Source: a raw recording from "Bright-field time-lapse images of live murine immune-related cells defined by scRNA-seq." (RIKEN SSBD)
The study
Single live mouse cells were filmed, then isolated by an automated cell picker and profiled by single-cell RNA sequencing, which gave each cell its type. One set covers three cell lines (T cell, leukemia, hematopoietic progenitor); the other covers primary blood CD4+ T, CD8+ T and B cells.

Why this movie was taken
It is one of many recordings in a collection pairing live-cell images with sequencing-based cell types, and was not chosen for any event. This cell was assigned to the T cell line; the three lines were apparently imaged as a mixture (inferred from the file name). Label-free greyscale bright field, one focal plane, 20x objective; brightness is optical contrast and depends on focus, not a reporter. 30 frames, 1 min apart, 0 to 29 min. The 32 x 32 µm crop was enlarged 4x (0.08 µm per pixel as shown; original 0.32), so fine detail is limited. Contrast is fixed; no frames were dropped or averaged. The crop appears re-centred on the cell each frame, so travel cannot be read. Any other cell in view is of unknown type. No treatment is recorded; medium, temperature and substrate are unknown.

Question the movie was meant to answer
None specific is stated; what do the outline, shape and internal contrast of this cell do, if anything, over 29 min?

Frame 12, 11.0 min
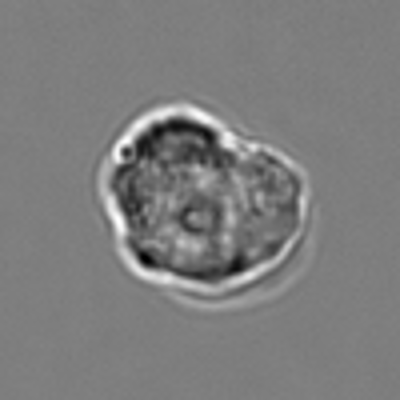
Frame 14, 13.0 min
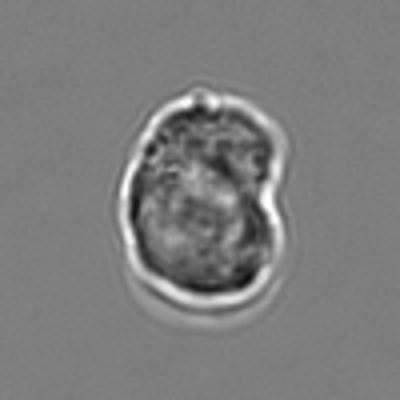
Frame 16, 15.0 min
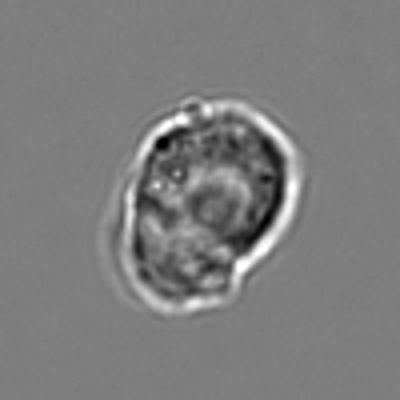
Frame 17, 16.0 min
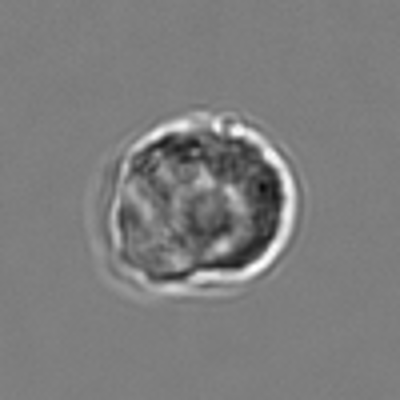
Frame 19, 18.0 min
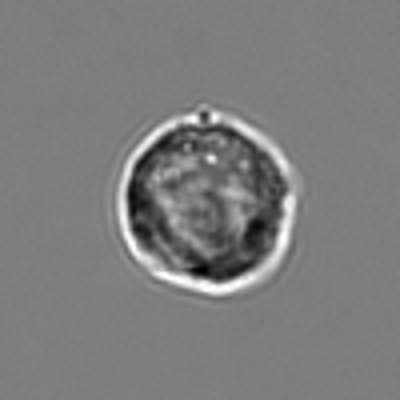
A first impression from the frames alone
One constriction site appears to travel in one direction along the cortex for about 5 min, away from the organelle/bead pole. Seen: a notch lies beside the dark-capped lobe at 11-12 min, level with the nuclear region at 13 min, slightly further on at 14 min, near the opposite end at 15 min, and is a shallow step at that end at 16 min. Its bearing changes in the same rotational sense throughout, by roughly 150-170 degrees. Part of this is turning of the cell (11-13 and 15-16 min), but the polar bead stays nearly fixed at 13-15 min while the notch moves on. The notes treat 14-15 min as an isolated event; the whole sequence looks like one continuing drift. Established: cortical constrictions in crawling lymphocytes usually stay fixed to the surroundings or move rearward with cortical flow. Inference: if the margin marks the front, this notch moves frontward, the unexpected direction. It may be a travelling contraction, or the organelle end may really lead. Successive notches that form and relax at 1 min sampling are the main alternative.

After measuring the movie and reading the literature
A dent seems to circle a T cell
In one mouse T-line cell a dent in the outline is found further round the edge in four of five successive one-minute steps, almost half-way round in all, but the pictures are too far apart to tell a travelling squeeze from the cell turning or from a series of separate dents.

This rounded T-line cell bulges and dents repeatedly over half an hour. The claim is that one dent travelled from beside the organelle end to the opposite pole between 11 and 16 min. It is one event in one cell, and the decisive test, imaging every few seconds with the cortex labelled, cannot be run here.

Evidence against the claim comes first. Counting the weak 17 min trace, 5 of 6 steps go one way, which a coin toss gives often (p=0.22); weighting by step size gives p=0.06. There is no advance from 11 to 12 min. Rotation of the cell itself is unresolved in the two steps that carry most of the travel. A later deep dent moves the other way and ends by the granules. None of four testable movies repeats it.

What is seen is a clear dent in all six frames, at 301, 295, 353, 14, 64 and 88 degrees, in a longer one-way chain than any of 300 frame shuffles, though p is 0.04 at a looser depth cut. Relative to the polar bead the dent shifts by roughly 60-85 degrees by 16 min, not 150-170, and the arc falls in 2 of 6 steps. Bead identity is uncertain because two particles are visible.

I favour turning, at about 45%. Interior texture rotates by 148 degrees over the same interval, though with the rim included. The dent sits 79-105 degrees to one side of a thin-haloed bulge in 4 of 6 frames; at 12 and 13 min it does not, and other dents in the movie show no such rule. So the reorienting bulge is a reading, and separate successive dents are a close rival.

Could processing produce it? No frames were dropped, averaged or duplicated. The dent is too deep to come from enlargement. But re-centred crops hide travel and could not reveal turning of the cell over the dish; a single focal plane shows only one optical outline of a three-dimensional cell, so rolling could move a dent; and one-minute sampling could join separate dents. The faint outer margin is probably optical and should not mark the front.

The record reports nothing of this and no paper was found. Nearest opened is PMC12148041, with contractile waves running rearward in swimming fly cells; waves also circle mouse blastomeres (PMC8982894). What remains new is at most one unlabelled example of uncertain direction. Cause and mechanism are untested.

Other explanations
1. Separate notches forming and relaxing, joined by eye (about 30%). For: jumps of 50-58 deg between frames; 25 notches in 20 of 30 frames; step-sign test not significant, p=0.22 and 0.06. Against: similar depth in six consecutive frames; 0 of 300 shuffles.
2. One contraction moving over the cortex away from the granule pole (about 12%). For: bead-to-notch arc rises in 4 of 6 steps, 11.8 to 24.6 um overall. Against: it falls in 2 of 6; cell rotation ambiguous; notch largely one-sided; at 24-26 min another deep notch goes the other way (67, 56, 13 deg) and ends beside the granule-rich end.
3. Bead slides over the surface, or bead identity switches, while the notch is fixed to the cell (about 11%). For: two particles; bead near-fixed in the image at 13-15 min. Against: granules also stay near the upper left or top.
4. Image artefact (about 2%), see full report.

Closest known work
Nearest opened: PMC12148041. Swimming Drosophila fat body cells; actomyosin waves travel over the surface (86% travelling), 91% peak in the rear half, sometimes a belt-like compression moving peristaltically to the rear. Same: a local squeeze moving along a cell. Differs: labelled actin, fly cell, rearward. Left as new: at most one label-free, one-sided example in a mouse T-line cell with unproven direction.
PMC8982894 (opened, passages read): periodic cortical contraction waves go round mouse blastomeres, 80 s period reported at blastocyst onset. Differs: periodic, embryo; here one pass.
PMC3914813 (abstract only, a check, not opened): protrusions travelling along the cell perimeter; near the favoured reading, but lamellipodia.
PMC7499394 (lymphocyte swimming; not in the open collection; known only as cited in PMC12148041): rearward cortical flow, minor role for deformation.
PMC10557721 (opened): no passage matched constriction or cortical ring.

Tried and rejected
Threshold-and-fill segmentation failed on broken halos; replaced by minimal path. Outer-fringe bearing as a front marker: it stays in the lower half of the image in most frames with a strong fringe, suggesting tilt, focus or illumination, so the faint margin is not a safe front marker. Polar correlation including the rim was repeated with the rim masked. Two-minute-lag rotation inconsistent. Granule-pole harmonic too weak after 14 min, and disturbed by dark neck lines at 25-26 min. A fixed notch-to-bulge offset as a rule of the whole movie was tested and rejected. Frame shuffling was judged too lenient and supplemented with step-sign tests.

